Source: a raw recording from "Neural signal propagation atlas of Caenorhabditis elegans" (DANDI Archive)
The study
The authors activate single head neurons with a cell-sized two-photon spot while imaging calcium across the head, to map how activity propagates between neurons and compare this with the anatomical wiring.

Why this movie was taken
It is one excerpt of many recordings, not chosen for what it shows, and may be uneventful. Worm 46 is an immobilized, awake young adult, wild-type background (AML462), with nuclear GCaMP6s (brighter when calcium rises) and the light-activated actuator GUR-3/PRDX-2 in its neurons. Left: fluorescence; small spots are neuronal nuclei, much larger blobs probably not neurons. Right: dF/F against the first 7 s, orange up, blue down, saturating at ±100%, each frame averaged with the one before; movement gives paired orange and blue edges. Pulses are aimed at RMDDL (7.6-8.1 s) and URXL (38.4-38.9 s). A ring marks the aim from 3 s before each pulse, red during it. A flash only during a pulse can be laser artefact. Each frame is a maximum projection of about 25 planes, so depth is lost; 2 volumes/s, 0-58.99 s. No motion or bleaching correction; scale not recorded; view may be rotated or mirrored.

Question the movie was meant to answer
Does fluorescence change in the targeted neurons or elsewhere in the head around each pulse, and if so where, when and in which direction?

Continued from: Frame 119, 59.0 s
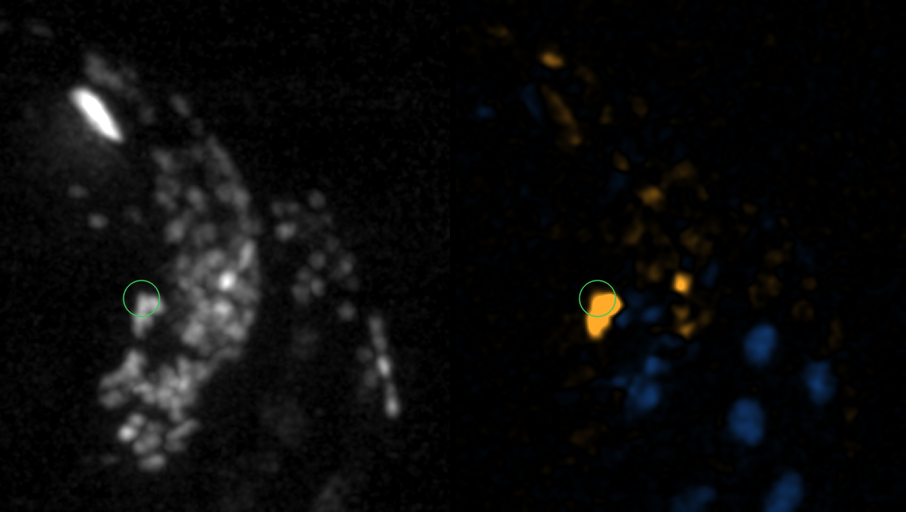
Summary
The head neurons signal through graded depolarization, which admits calcium and, after a lag, brightens nuclear GCaMP6s. GUR-3/PRDX-2 lets a light pulse start that chain in one chosen cell. Before the first pulse the neurons were fairly quiet. After the RMDDL pulse (recorded at 7.6-8.1 s), calcium in RMDDL or a cell beside it rose from about 8.5 s to about three times baseline, crested at about 14-18 s and declined slowly, leaving a residue to the end. An adjoining nucleus peaked near 15 s and faded sooner. After the URXL pulse (38.4-38.9 s), URXL rose from about 39.5 s, crested near 42.5 s and eased slowly, while two adjoining nuclei joined from about 42-43.5 s and kept the merged dF/F saturated to 59.0 s. Two other neighbours rose from 39.5-40.0 s, fell by half or more by 44.5 s and reached baseline by about 50 s. A nucleus beyond the end of the elongated body rose from 40.5 s to about four times baseline at 47 s, then declined after 54 s. Another, near the RMDDL site, brightened from about 42.5 s, most steeply at 45.5-47.0 s, and remained high. Large, probably non-neuronal bodies fluctuated together before and after the pulses, probably through movement in depth.

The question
Partly answered. Fluorescence clearly increases at both targets: from 8.5-9.0 s at RMDDL and 39.5 s at URXL, both building over seconds, so neither is a flash artefact. A separate one-sweep flash fills the RMDDL ring at 7.0 s, and a weak one may precede URXL's rise at 38.0 s; these are probably laser light, so the recorded pulse times may run slightly late. Crowding and projection leave cell identity uncertain. Elsewhere, rises in the nucleus adjoining RMDDL (about 9.5-15 s) and two neighbours of URXL (39.5-41.0 s) are the best short-latency propagation candidates, but direct excitation is possible. The distant nucleus beyond the elongated body (40.5-47 s) is the best candidate free of that objection, but it and the later rise near the RMDDL site may be spontaneous. Decreases occur, but none can be tied to a pulse. With one pulse per target, causation beyond the targets is not established.

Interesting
1. Both target signals far outlast half-second pulses, although raw fluorescence shows each slowly falling while dF/F is still saturated. Lingering peroxide signalling or self-sustained calcium entry could explain this. I am confident of the persistence, unsure of the cause. Varying pulse length, and blocking voltage-gated calcium channels, would help separate them.

2. Two nuclei well away from URXL, one near the RMDDL site and one beyond the elongated body, rise over the seconds after the URXL pulse and surge together at 45.5-47.0 s, while their immediate neighbours hardly change. They could be slow, perhaps peptidergic, followers or spontaneously active cells. Confidence in the rises is fairly high, in a link to URXL low. Repeated URXL pulses, sham pulses, cell identification and *unc-31* mutants, which impair dense-core vesicle release, would test it.

3. A group of initially bright nuclei between RMDDL and the lower cluster sinks steadily from about 13 s to about a third below baseline by the end. Neighbouring clusters keep nearly all their brightness and the group does not follow the large bodies, so uniform bleaching or a shared depth shift explains it poorly; waning spontaneous activity, inhibition or local displacement remain. Confidence in a calcium change is moderate to low; a calcium-insensitive reference with 3D tracking, then unstimulated controls, would decide.

